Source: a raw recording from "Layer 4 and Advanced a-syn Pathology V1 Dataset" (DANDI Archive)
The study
Alpha-synuclein preformed fibrils, which seed Lewy-like aggregates, were injected into mouse primary visual cortex (V1), and neuronal calcium was imaged there in vivo months later. The collection follows activity in layer 4 (3-6 months after injection) and, in other mice, at an advanced stage of pathology.

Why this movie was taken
It is one recording of many, not chosen for what it shows. It is a visual stimulation run (labelled DG, read as drifting gratings) 3 months after injection in a live Scnn1a-Cre:GCaMP8s mouse. The file does not say whether this mouse got fibrils or was a control, and stimulus times are not stored. Two-photon imaging of GCaMP8s, targeted mainly to layer 4 excitatory neurons; it brightens when they fire and does not label aggregates. Left: fluorescence, fixed contrast. Right: same field, dF/F above each pixel's 30th percentile, black 0% to white +129%; fine speckle is noise, embossed edges are tissue motion. Raw rate 10 Hz, 4 frames averaged, so 0.4 s per frame; 150 frames, 0-59.6 s, cut from the middle of a 1500-frame run. Frames were rigidly aligned and smoothed; brief events are blurred. Scale not recorded; view may be rotated or mirrored.

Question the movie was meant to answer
Which cells in this V1 field change in calcium during the visual stimulation run, when, and how are they related in time and space?

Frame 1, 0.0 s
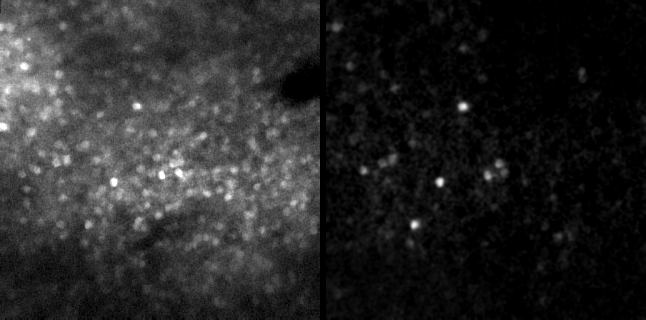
The field holds a dense band of small, closely packed cell bodies in mouse V1, most of them probably layer 4 excitatory neurons, the main cortical target of visual input from the thalamus. The black gap at the edge of the tissue is probably a blood vessel, which carries no GCaMP. When these neurons fire, calcium enters through voltage-gated channels and binds GCaMP8s, so a brighter soma reports recent spiking, smoothed here over 0.4 s. In mouse V1 generally, neurons preferring different orientations are intermixed, so a drifting grating should recruit a sparse, scattered subset, and neighbours need not fire together. The run asks which cells respond, and when; fibril-seeded aggregates could alter this, but they are unlabelled and this animal's treatment is unknown.

At this moment activity is sparse. Three well-separated neurons stand far above their own baselines, while a tight cluster of three cells, and a looser group across the band, are moderately raised. Most other somata, including many with bright resting fluorescence, show little change, so their brightness probably reflects indicator level or steady calcium rather than a current response. Scattered co-activity fits a shared stimulus or spontaneous firing; one frame cannot separate them, nor show whether these signals are rising or decaying.

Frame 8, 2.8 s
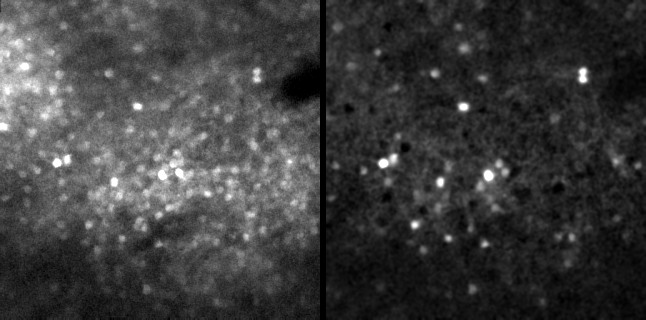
V1 activity widens in steps rather than as one volley, which suggests that input is recruiting neurons at different times. One member of the central three-cell cluster jumps within 0.4 s and stays high while its two neighbours remain only moderate. Two touching cells near the presumed vessel climb together more gradually. In the looser group across the band, one neuron rises abruptly between 1.6 and 2.0 s beside a partner that climbs slowly, and several scattered cells join at about the same time.

The three neurons active at the start stay raised. In mouse V1, GCaMP8s fluorescence falls by half in roughly 0.1-0.2 s once a visual response ends (PMC10060165), so they probably keep firing. Between the somata, the signal is low at 1.2-1.6 s, then builds by about a third to 2.8 s, probably as axons and dendrites share rising network or thalamic drive. It scales with each region's resting fluorescence and the somata stay in focus, so neither stray light nor a focus shift explains it well. The cell-sized dark spots within it lie on resting somata that stay close to their own baselines, so they are probably quiet neurons. A grating response is plausible, but without stimulus times spontaneous or arousal-related activity fits too.

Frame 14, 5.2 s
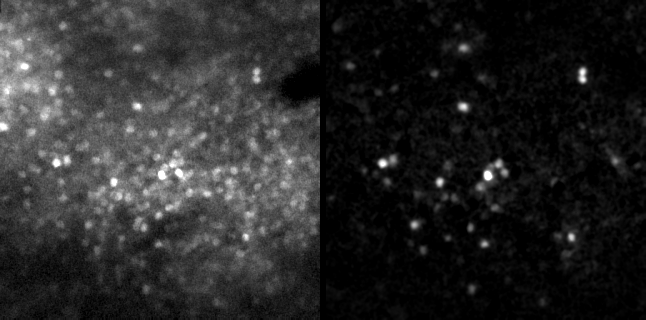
Shared drive to this patch of V1 appears to ebb while a small set of neurons keeps firing. The signal between somata falls by about half just after 2.8 s, holds until 4.0 s, then drops close to baseline by 5.2 s, probably as axons and dendrites carry less collective input. The somata stay in focus throughout. The cell-sized dark spots fade with the background, which supports reading them as quiet neurons against raised neuropil.

Several moderately active scattered neurons dim too, partly because they lose overlapping neuropil signal. The central cluster's dominant cell and the touching pair near the presumed vessel stay strongly raised, and that cell's two neighbours climb modestly until 4.0-4.8 s before slipping. One neuron near the vessel-side end of the band, far from these and moderately raised since about 2.4 s, jumps to its peak between 4.0 and 4.4 s, as the background falls. Such independent timing suggests cell-specific input, perhaps grating preference, but spontaneous firing remains possible.

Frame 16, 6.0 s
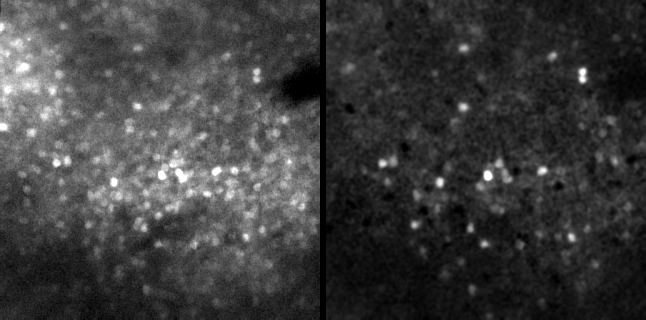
Shared drive to this V1 patch probably returns, recruiting new neurons rather than simply boosting the active set. Between 5.2 and 5.6 s the signal between somata rises across the tissue and then holds, probably as axons and dendrites carry renewed collective input. The rise is roughly a third of resting fluorescence in bright and dim regions alike, which argues against a uniform light offset, and the somata keep their contrast, which argues against a focus shift. The returning dark spots lie on neurons that stay near baseline.

Beside the central cluster, a fourth cell rises in contact with one neighbour and makes the two look elongated. Another neuron in the band, on the vessel side of the cluster, rises over both steps to 6.0 s, so its firing probably builds. One more appears near the touching pair, and a few cells beside the vessel-side end of the band rise weakly by 6.0 s. The dominant cluster cell and the pair stay high, while several earlier-active neurons dim despite the brighter background, suggesting their own firing is waning. This turnover could reflect a changing grating or a spontaneous network event.

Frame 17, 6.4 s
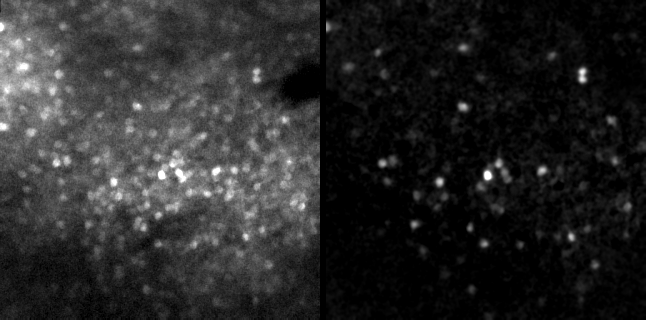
The 5.6-6.0 s rise between somata ends in about one 0.4 s step, with the tissue near baseline while a sparse set of neurons stays active. Collective input to axons and dendrites has probably dropped: GCaMP8s in mouse V1 halves in roughly 0.1-0.2 s after a visual response ends (PMC10060165), fast enough for a tissue-wide fall this abrupt. The somata look crisper mainly because the haze between them has gone; their own contrast over that haze has not increased. The dark spots vanish with the background, as expected for quiet neurons no longer outshone by their surroundings.

The central cluster's dominant cell and the touching pair near the vessel stay strongly raised, so probably keep firing. Many other active somata dim, partly through lost neuropil signal. A few neurons far across the tissue from the vessel brighten slightly, and one just beyond it on the band side and a weak cell near the band's middle hold steady, while the background falls. They are probably newly or still firing.

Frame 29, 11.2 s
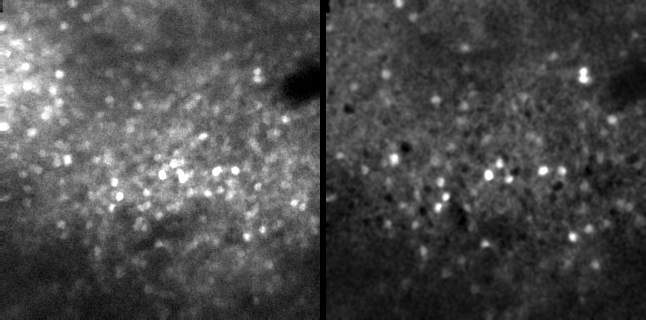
The active ensemble in V1 turns over while a core keeps firing. The central cluster's dominant cell and the touching pair near the vessel stay strongly raised throughout. In the loose group across the band, one neuron switches on between 7.2 and 8.0 s, and its adjacent neighbour climbs more slowly from 8.8 s, becoming bright by 11.2 s. Farther out, one member of a close pair fades as the other rises. A lone neuron on the far side of the band declines, while another rises by 8.0 s and wanes by 11.2 s. Several of these changes persist when the background is low, so they probably reflect cell-specific firing, consistent with changing grating input or spontaneous activity.

The signal between somata rises briefly at 8.0 s, then builds from 9.6 to 11.2 s, ending nearly half above its resting level, the strongest rise so far. Shared drive or arousal could explain it. A ragged field edge at 11.2 s hints at slight motion, but the somata are still sharp, and the returning dark spots lie on resting cells that gain less than their surroundings, so they are probably quiet neurons rather than displaced ones.

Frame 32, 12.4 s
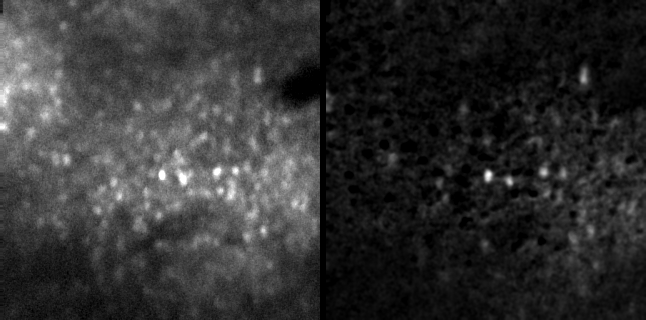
V1's apparent quieting here is probably part real decline and part tissue movement. From 11.2 to 11.6 s, while the somata are still fairly crisp, the signal between them falls and both bright neurons in the loose group across the band dim, which fits waning input and firing. A few neurons, one of them between that group and the lone active cell beyond it, brighten at 11.6 s, then fade.

From 12.0 s the somata smear together and lose contrast, so the brain is probably shifting within frames and out of the focal plane, perhaps because the mouse moves. The strongest neuropil rise came just before this, at 11.2 s, so arousal or the start of running could lie behind both. Most dark spots are still resting somata against brighter surroundings, but by 12.4 s some fall below their own baseline, as expected for cells displaced from focus.

The central cluster's dominant cell and the fourth cell beside it stay raised despite this, so they probably remain active, while the cluster's other members fade. The touching pair near the vessel dims and blurs into one, so its decline cannot be separated from motion.

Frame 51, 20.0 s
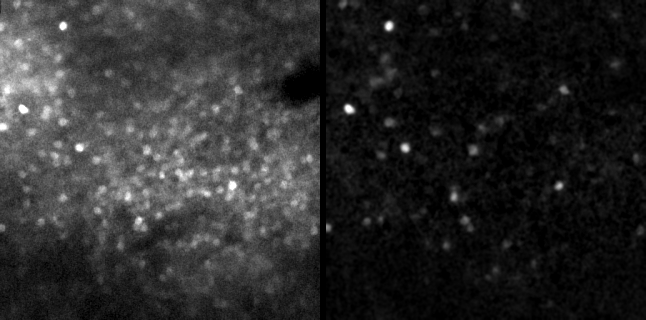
V1 hands activity from one sparse ensemble to another, and the long-active core finally falls silent. The somata are crisp again from 14.0 s, yet dark spots still show at 14.4 s and go only as the signal between somata falls, so they mark quiet neurons more than displaced ones. The touching pair near the vessel stays weak even in focus and is lost by 17.6 s, so its decline was at least partly real. The central cluster's dominant cell fades more slowly, to near baseline by 20.0 s, probably through dwindling firing, since GCaMP8s clears faster.

A transient group along the band's lower-activity edge, away from the vessel, is raised at 14.8 s and wanes by 18.8 s. Within it, one neuron of a close pair leads and its partner catches up by about 16.8 s. At that time another neuron inside the band's edge switches on and stays raised. Four widely separated neurons, weakly raised from about 16.8 s, then brighten strongly together by 18.8 s and remain high, while the signal between somata rises only slightly. Such selective, scattered recruitment fits a shared grating preference, but spontaneous co-activation remains possible.

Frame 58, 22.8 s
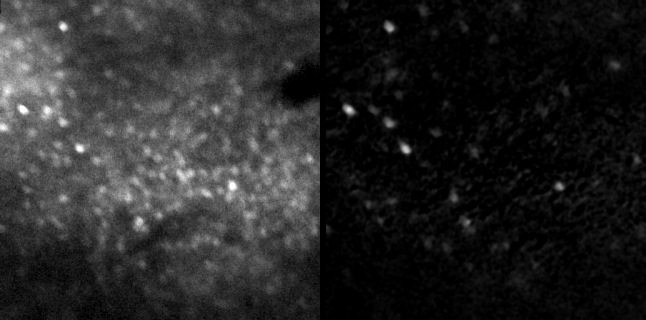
V1's current ensemble persists while it gains two local members. The four separated neurons that rose together by 18.8 s stay raised for several seconds, too long for GCaMP8s decay after one burst, so they probably keep firing; the one inside the dense band weakens most. In the loose group across the band, between two of these persistent cells, a weakly raised neuron climbs to a peak near 22.0 s, and a nearly silent neighbour joins it at about the same time. Both stand out at 22.4 s despite a low background, so their firing probably increased. This staggered local recruitment fits shared input or recurrent excitation, though neither is shown. Meanwhile, a neuron near the presumed vessel and several in the band wane while still in focus.

The signal between somata falls by 21.6 s, returns weakly at 22.0 s and is gone at 22.4 s, with the somata equally crisp each time. GCaMP8s is fast enough to follow collective input at this pace, so the flicker is probably neuropil activity. At 22.8 s somata stretch along one direction and lose contrast, so the final dimming is partly movement.

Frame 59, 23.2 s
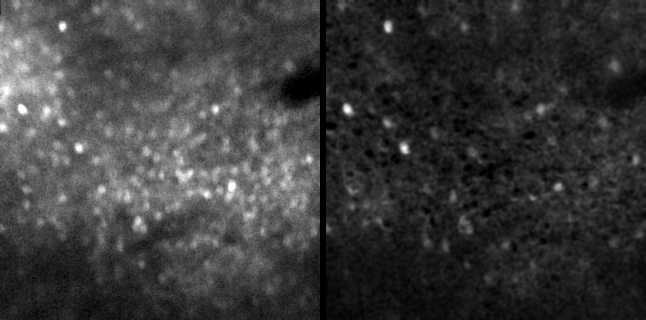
V1's persistent ensemble comes through this movement largely intact, while one neuron between the dense band and the presumed vessel becomes active. That cell was only a faint patch at 22.8 s and is now a compact bright soma in both fluorescence and dF/F. New firing is likely, since GCaMP8s can rise well within 0.4 s, but part of the gain may be its return to focus. The four separated neurons remain raised, so they probably keep firing, whereas the later recruits in the loose group across the band fade relative to their brighter surroundings, one of them nearly to background.

The signal between somata rises by about a third across the tissue. Collective input probably contributes, since most dark spots lie on resting somata that stay near baseline while their surroundings brighten. Movement adds to the picture: somata sharpen from their smear at 22.8 s without fully regaining contrast, and the ring-like outline of one cell at the band's edge suggests a slightly shifted focal plane.

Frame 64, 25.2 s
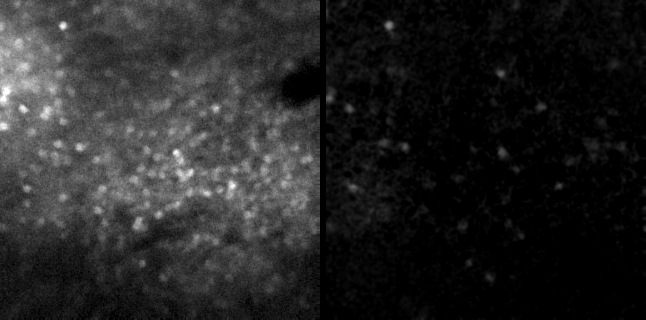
V1 passes activity from the persistent ensemble to a few new neurons. One of the persistent cells in the loose group begins dimming by 23.6 s, while its strongly active partner stays high to 24.0 s and then drops by 24.4 s. The distant member of this ensemble declines more slowly and is still raised at 25.2 s. This staggered decline suggests that their firing ends cell by cell, even if a shared input recruited them together.

In the middle of the dense band, one neuron jumps between 24.0 and 24.4 s, stays bright at 24.8 s and mostly fades by 25.2 s, with a close neighbour raised more weakly. Such a brief transient fits a short burst. A second neuron, outside the band, appears at 24.4 s, strengthens by 24.8 s and remains visible against the low background. A new grating could have recruited both, but spontaneous firing fits too. The tissue is moving again, because somata lose contrast across the field from 24.4 s, so part of either gain could be a cell brought into the focal plane.

The final tissue-wide dimming comes in one step while the somata are still soft. Refocusing therefore does not explain it, and collective input has probably dropped.

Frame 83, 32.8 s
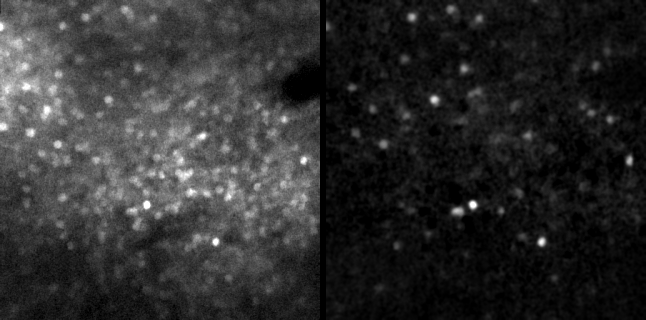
V1 falls nearly silent, then over several seconds recruits its broadest ensemble since the opening 12 s. By 26.4 s most somata are near or below baseline yet crisp, so this lull is hard to blame on blur, though focal depth may contribute. One neuron at the band's edge away from the presumed vessel is already firing and remains raised. The distant survivor of the previous ensemble fades out by 28.8 s.

Between 27.6 and 28.8 s, that neuron's neighbour and several widely separated cells, many in the sparser tissue outside the band, switch on. They still stand out at 30.4 s when the background drops, so the recruitment is probably real firing. The neighbour then strengthens and overtakes the first neuron by 32.8 s as the latter wanes. Another neuron just beyond the band becomes the brightest only between 30.4 and 31.6 s, while cells near the vessel strengthen.

This grouped onset with later additions fits a new grating recruiting cells of similar preference, or a spontaneous or arousal-linked event.

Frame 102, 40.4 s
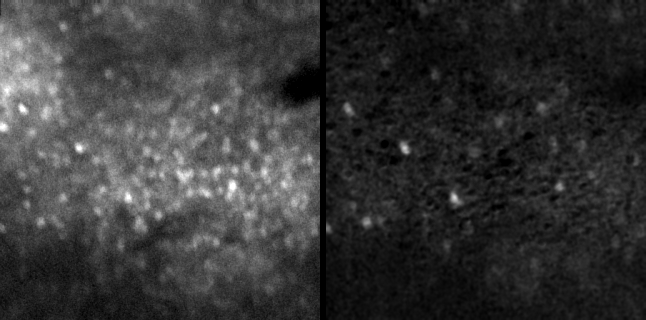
V1's broad ensemble shuts down, a few band neurons take over briefly, and after a second lull neurons from the 17-24 s ensemble fire again. The broad ensemble mostly holds to 34.0 s, but by 35.2 s many outlying members are lost and the brightest cells, at the band's edge and just beyond it, have dimmed. Movement softens the somata at 35.2-36.8 s, but the lost members are still missing when the tissue is crisp again, so this near-collective decline is probably real and fits the end of a shared drive, perhaps a grating. One neuron on the vessel side of the band flares to a peak near 36.4 s, as the others wane, and fades while still visible at 38.0 s.

At 38.0 s the dF/F is almost black although the somata are crisp, many with dark centres, as expected when GCaMP is excluded from the nucleus. Blur therefore cannot explain the lull, though a depth shift could contribute. By 39.2 s one neuron far from the vessel and another in the band brighten, and a cell beside the fading edge pair, faint at 38.0 s, is stronger by 40.4 s. All three were active together around 18-22 s, and they return while the somata are crisp, so the same group has probably been driven twice, perhaps by a repeated stimulus or by recurrent wiring. Stretched somata then mark movement at 40.4 s, so other apparent recruits are uncertain.

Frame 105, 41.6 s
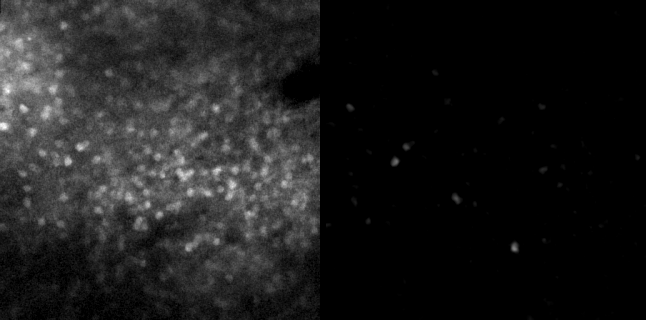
V1 adds two well-separated neurons to its sparse set while the earlier members wane. One lies beside the bright neuron far from the presumed vessel; the other sits just outside the band's edge away from the vessel. Both are already rising at 40.8 s. The second peaks at 41.2 s as the background falls, while the first holds, and although both have weakened by 41.6 s they remain the brightest cells in dF/F. New firing is likely, and their near-simultaneous onset fits shared input or chance spontaneous activity. The first cell emerges where a dark spot lay at 40.4 s, so part of its initial gain may be its return to focus. A similar spot nearby simply disappears, so refocusing does not by itself create a bright cell.

The two brightest cells at 40.4 s fade over the next second, partly through lost background. The stretched somata have regained their contrast by 40.8 s while the signal between them is still high, and that signal collapses only at 41.2 s. Movement therefore explains little of the rise, and a fall in collective input is the likelier cause of the collapse.

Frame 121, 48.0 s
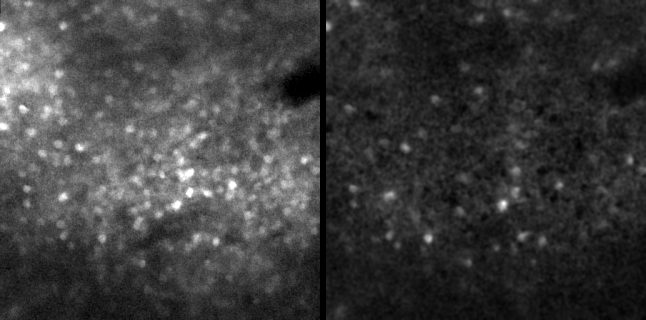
V1 goes through two separate bouts of sparse firing, divided by a blurred interval. A neuron in the dense band and another at the band's vessel-side end rise by 42.8 s, while the tissue is still crisp, and peak at 43.6 s, so both probably fire. At 43.2 s, before the worst blur, the central cluster's dominant cell and one neuron of the loose group, both strongly active in the first 12 s, flash on again. The band cell is lost by 44.8 s, with somata sharp again, while the vessel-side cell fades gradually. The mesh and dark spots at 43.6 s accompany hazy somata and a one-sided brightening, so displacement probably shapes much of that frame.

By 46.0 s, with crisp somata and low background, a different scattered set is raised. One neuron at the band's edge away from the vessel holds, then strengthens to become the brightest by 48.0 s. A nearby pair outside the band joins by 46.8 s, and other distant cells appear later. Several of these, including one of that pair, belonged to the broad 28-34 s ensemble, so that group is partly re-engaged. This staggered build-up fits selective grating drive or spontaneous network activity. The tissue-wide rise at 48.0 s comes with somata in focus, so it is probably collective input, with the dark spots marking quiet cells.

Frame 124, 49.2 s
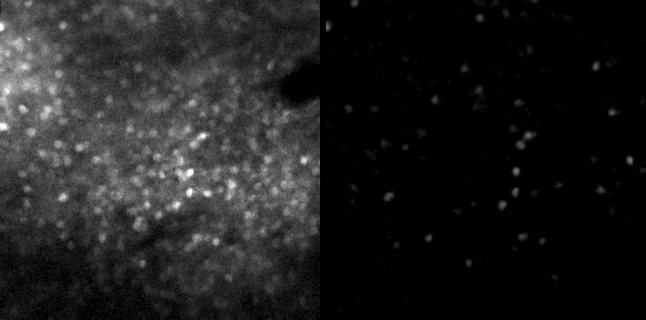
V1's scattered ensemble thins, while a short file of neighbouring neurons becomes active across the dense band. The cell that was brightest at the band's edge fades steadily as two neurons just inside it, already rising at 48.0 s, brighten by 48.4 s, the farther one most sharply. Two touching cells deeper in the band then stand out by 48.8 s, one of them weakly raised beforehand, and remain visible at 49.2 s despite lost background, so increased firing is likely. This order could reflect local recurrent excitation or shared input, but a few neurons starting within two or three 0.4 s steps do not show a travelling wave. Separate cells near the presumed vessel also brighten by 48.4-48.8 s, while a distant outlying neuron has already dimmed by 48.4 s.

The signal between somata falls over three successive steps while the somata keep the same contrast, so waning collective input followed by GCaMP8s decay explains it better than refocusing. The dark spots fade with it, as expected for quiet neurons.

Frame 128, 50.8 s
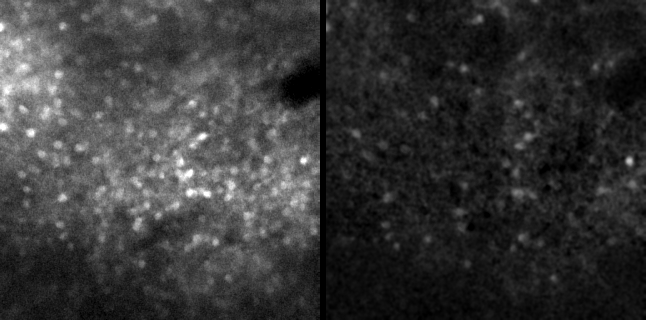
V1's short file of active neurons loses drive gradually, then part of it persists through a tissue-wide signal rise. From 49.2 to 50.0 s the file's members and the scattered cells near the presumed vessel dim together while the somata are still crisp and the background is minimal. Waning firing followed by calcium clearance fits this better than blur. This shared decline adds no support for activity travelling along the file.

At 50.4 s the signal between somata jumps in one step and stays up at 50.8 s. GCaMP8s can rise this fast, and the somata do not lose contrast, so collective input is the likelier cause; in mouse V1, neuropil responds strongly to gratings and fluctuates coherently over at least 200 micrometres (PMC5519560). The returning dark spots are resting cells left behind by this rise. Against this background, a lone neuron at the band's vessel-side end, a member of the 28-34 s ensemble, brightens most and holds, so its firing probably increases. The touching pair remains visible, whereas the file's outer member sinks into the background, consistent with falling activity.

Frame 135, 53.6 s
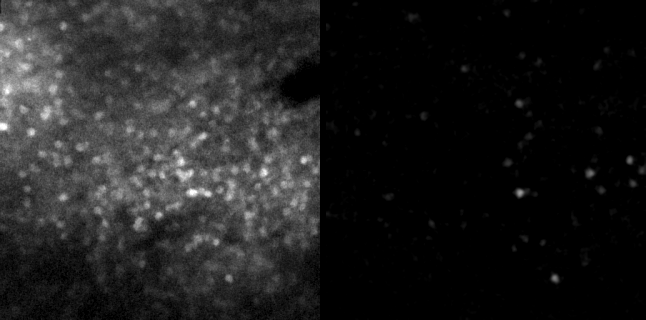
V1 moves from a widespread raised signal to a few independently timed neurons. The lone cell at the band's vessel-side end stays high through 52.0 s, and a neighbour below it strengthens by 51.6 s, so both probably fire during the raised phase. About half of the neurons active in this phase also fired in the 28-34 s ensemble, more than chance overlap would give. A diffuse patch beside them brightens at 51.2 s and fades by 52.0 s. It is local, so it is probably neurites or an out-of-focus cell rather than tissue-wide drive.

Between 52.0 and 52.8 s, one member of the touching pair in the band jumps while its partner fades, and a distant outlying neuron switches on. Another neuron, between the pair and the vessel-side end, rises from 52.4 s and peaks at 53.2 s. All three dim by 53.6 s. They brighten as the background falls, so new firing is likely, from selective grating input or spontaneous activity.

The signal between somata declines over several steps while the somata remain in focus, compatible with waning collective input and GCaMP8s decay; the dark spots fade with it because quiet cells no longer stand out.

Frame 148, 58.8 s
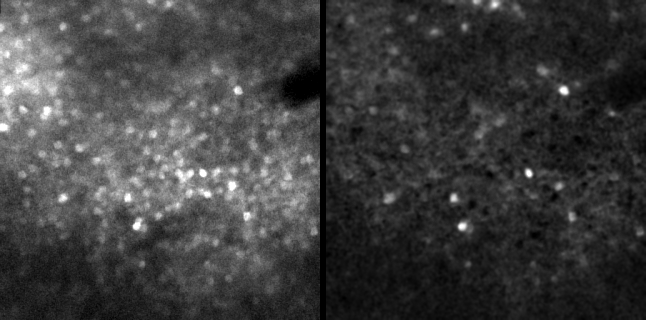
V1 falls nearly silent, then recruits another sparse ensemble. From 53.6 to 55.2 s the touching pair in the band, the outlying neuron and the vessel-side cells fade while somata stay crisp and the background low, so their firing probably ceases. By 55.6-56.0 s the background rises weakly and one band neuron brightens, then dims by 57.2 s, while two neurons at the band's edge away from the presumed vessel become faintly active.

Between 57.2 and 58.0 s those three strengthen as a neuron near the vessel jumps from near baseline; cells far across the tissue also brighten. At 58.8 s they remain raised; one edge neuron is still climbing, and another band cell has joined. One of the edge neurons, the cell near the vessel and several other members also fired together around 18-22 s, so this is partly the same group again. Their sharp fluorescence makes real firing likely, and the scattered, near-common onset fits shared grating drive or a spontaneous event. The signal between somata also rises with the somata in focus, suggesting collective input.

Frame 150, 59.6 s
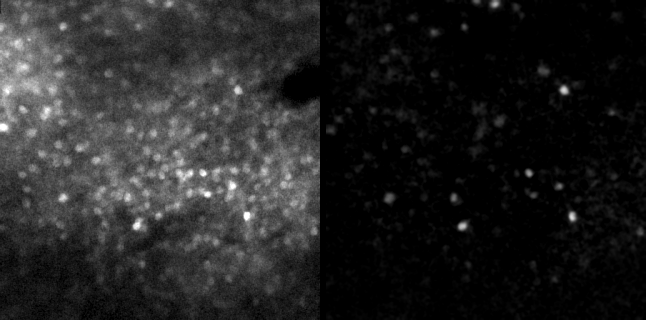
V1's last ensemble begins to wane cell by cell, with one member still gaining. The band cell that had just joined at 58.8 s brightens sharply by 59.2 s and stays high at 59.6 s in both fluorescence and dF/F, although the background falls, so its firing very probably increased. The edge neuron that was climbing at 58.8 s has levelled off and stays bright. Over the same steps the neuron inside the dense band fades most, while the other edge cell and the neuron near the vessel dim but remain raised. A weak cell near the fading band neuron emerges at 59.2 s and persists. These opposite changes point to cell-specific firing within a loosely shared event, whether grating-driven or spontaneous.

The signal between somata falls over two steps with the somata in focus throughout, compatible with waning collective input and GCaMP8s decay. The dark spots vanish with it, as quiet cells no longer stand out, and some of the milder dimming is lost neuropil signal.

